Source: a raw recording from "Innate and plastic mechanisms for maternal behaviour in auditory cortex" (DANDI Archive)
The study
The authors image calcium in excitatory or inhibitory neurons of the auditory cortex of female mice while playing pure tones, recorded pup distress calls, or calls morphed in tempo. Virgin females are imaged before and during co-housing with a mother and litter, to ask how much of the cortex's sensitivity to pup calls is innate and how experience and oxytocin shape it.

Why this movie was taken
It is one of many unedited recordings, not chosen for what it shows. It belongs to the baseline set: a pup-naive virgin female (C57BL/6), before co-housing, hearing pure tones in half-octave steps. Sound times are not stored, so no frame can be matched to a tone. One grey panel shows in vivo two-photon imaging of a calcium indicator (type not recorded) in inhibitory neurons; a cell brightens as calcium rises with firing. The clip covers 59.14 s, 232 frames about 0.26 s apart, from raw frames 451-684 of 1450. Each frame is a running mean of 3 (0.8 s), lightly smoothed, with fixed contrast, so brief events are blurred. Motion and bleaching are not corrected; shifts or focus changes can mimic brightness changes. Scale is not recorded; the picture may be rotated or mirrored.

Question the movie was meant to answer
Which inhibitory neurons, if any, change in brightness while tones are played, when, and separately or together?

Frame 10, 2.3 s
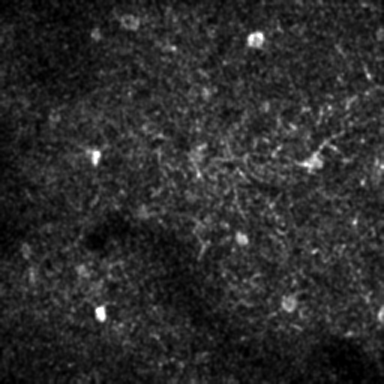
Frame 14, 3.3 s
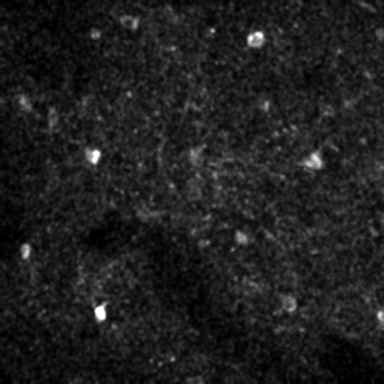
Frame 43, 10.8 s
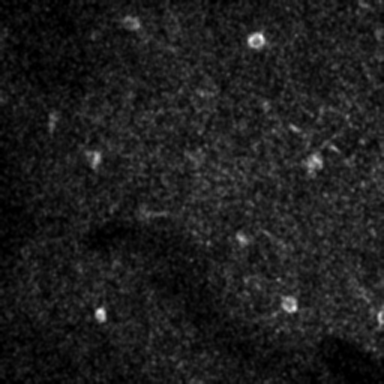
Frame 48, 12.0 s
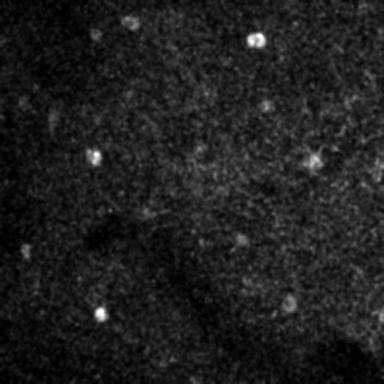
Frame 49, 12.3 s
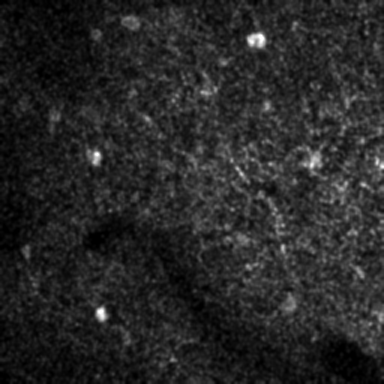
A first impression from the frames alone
Eight neuropil flares fit one 20-frame clock, with four empty slots. Seen: flares begin near 1.9, 12.2, 17.4, 32.7, 37.8, 42.9, 48.1 and 58.3 s, all within about 0.1 s of multiples of 5.12 s (20 frames). Slots near 7.1, 22.5, 27.6 and 53.2 s show no strong flare. The earlier notes report the same spacing in two other tone recordings. Inference: a timed external trigger, most simply the tones, drives the flares directly or through movement. The empty slots matter most: they could be silent trials, ineffective frequencies or levels, or trials in which the mouse did not react. That would make the flare a trial-by-trial readout even though sound times are not stored.

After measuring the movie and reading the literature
Cortex background flashes on a hidden tone clock
In a mouse hearing tones, the fine processes of inhibitory neurons flashed strongly eight times, always on a 5.1-second beat counted from the start of the recording, and skipped four beats, probably because each beat is a tone and some tones have little effect there.

Not tested, because the data were unavailable: the stimulus log, silence, behaviour and the other raw frames. The cause is therefore inferred; the rhythm is seen.

With bright cell bodies masked, inhibitory neuropil flares strongly eight times, 8 of 8 at one point of a 20-frame cycle; 4 of 12 slots are empty. Twenty frames is the best of 136 periods, 5.12 s at the recorded rate. One further peak of 0.35 dF/F at frame 217 is off the clock. Two bright somata stay nearly constant while surrounding neuropil rises 1.3- to 2.2-fold, so this is not laser or gain. Frame steps are no larger at slots than between them (p=0.58). Averaging has no 20-frame scale, and the phase follows raw frame number rather than clip frame number, so processing and excerpting did not create it.

The strongest evidence is the common phase. In 3 of 4 tone movies, from 2 of 3 mice, flares begin at raw frames divisible by 20, within about a frame; 25 of 29 peaks are on this clock. A trigger tied to scan start must set it, and tones are the obvious candidate. The exception is NV41: it heard tones, yet shows no clock, although injected flares of 0.05 dF/F would have been found. The clock is therefore not general to tone recordings. Two call movies do not show it either.

Are empty slots ineffective tones? Maps nine slots apart resemble each other more than chance (9 pairs, 3 movies, p=0.0013), the only such lag from 1 to 10. Without the empty main pair and a contaminated NV25 pair it is p=0.0002 (7 pairs); in the two movies other than main, p=0.013 (5 pairs). This fits nine half-octave tones in fixed order, 72 trials in 1450 frames (inference). Against it, flare slots alone give p=0.069 (4 pairs), NV25 alone p=0.082, and only one of main's four empty slots has its partner within the clip, also empty. Silent trials in the cycle or frequency-dependent arousal would repeat too. In rec_15980886, movement is slightly slot-locked (p=0.02).

Biologically this is ordinary. Neuropil that follows stimuli is known in visual cortex (PMC5519560), and neuropil affecting frequency maps in auditory cortex is known as contamination (PMC7269667). The source paper could not be opened and probably states the interval. What is left is practical: tone slots, and perhaps tone identity up to a label, can be recovered in some recordings without stored sound times.

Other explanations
1. Sound-triggered arousal or movement, with empty slots as trials the mouse ignored: about 15% as main cause. For: flares are broad and share structure (low-pass map correlation up to 0.96); in rec_15980886 shift steps are larger at slots than mid-slot (0.41 v 0.32 px, p=0.02). Against: no such difference in main (p=0.58) or NV25 (p=0.48); step size does not follow flare size in any of 3 movies; nine-slot repetition. Behaviour was not recorded.
2. Silent or catch trials in the cycle for the empty slots: about 15%. They would also repeat at lag 9. Against, only if both NV33 recordings share one order: position 0 mod 9 is empty in main (0.05) but largest in rec_15980886 (0.30).
3. Scanner, laser or light event: about 3%. Against: two bright somata do not scale; 4 of 12 slots are empty.
4. Spontaneous slow rhythm: under 2%. Against: common phase from file start in two mice.
5. Axial movement locked to sound: about 5%; untestable here.

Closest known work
Nearest opened: PMC5519560 (passages read). Two-photon neuropil in mouse V1 responds to gratings more reliably than somata and is spatially coherent. Same: stimulus-driven broad neuropil calcium. Differs: vision, not an inhibitory-only label, known stimulus times. Left as new: inhibitory-labelled auditory neuropil, and recovery of slot times, with probable nine-slot repetition, from recordings without stored sound times.
PMC7269667 (passages read): neuropil signal changes best frequencies and can introduce apparent tonotopic order in auditory cortex. Differs: treated as contamination.
PMC6901683 (passages read): tones 4-64 kHz at 6-10 s intervals, two-photon A1. Differs: Thy1-GCaMP6s, quarter-octave, somata.
PMC4460767 (passages read): tone tuning of A1 VIP cells; no neuropil readout in the passages read.
PMC8387235 (passages read): related maternal-behaviour study; no imaging tone timing in the passages read.
PMC9905016 (abstract only): sound-evoked activity in visual cortex predicted by small body movements; supports rival 1.
PMC6338468 (abstract only): synchronous neuropil of a striatal interneuron class.

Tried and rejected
Gain or laser artefact: rejected by two bright somata. Clip, averaging or video-coding cycle: rejected. In-plane motion: rejected as main cause in main and NV25; small slot-locked motion remains in rec_15980886. 40-frame period: weaker than 20 in all six movies. Shared tone order across mice: profiles differ, undecidable. Discarded as faulty: soma traces in a check and per-cell ratios in a check (coordinates offset by the sheet header); the main-movie motion list in a check (first slot before the clip), redone in a check.

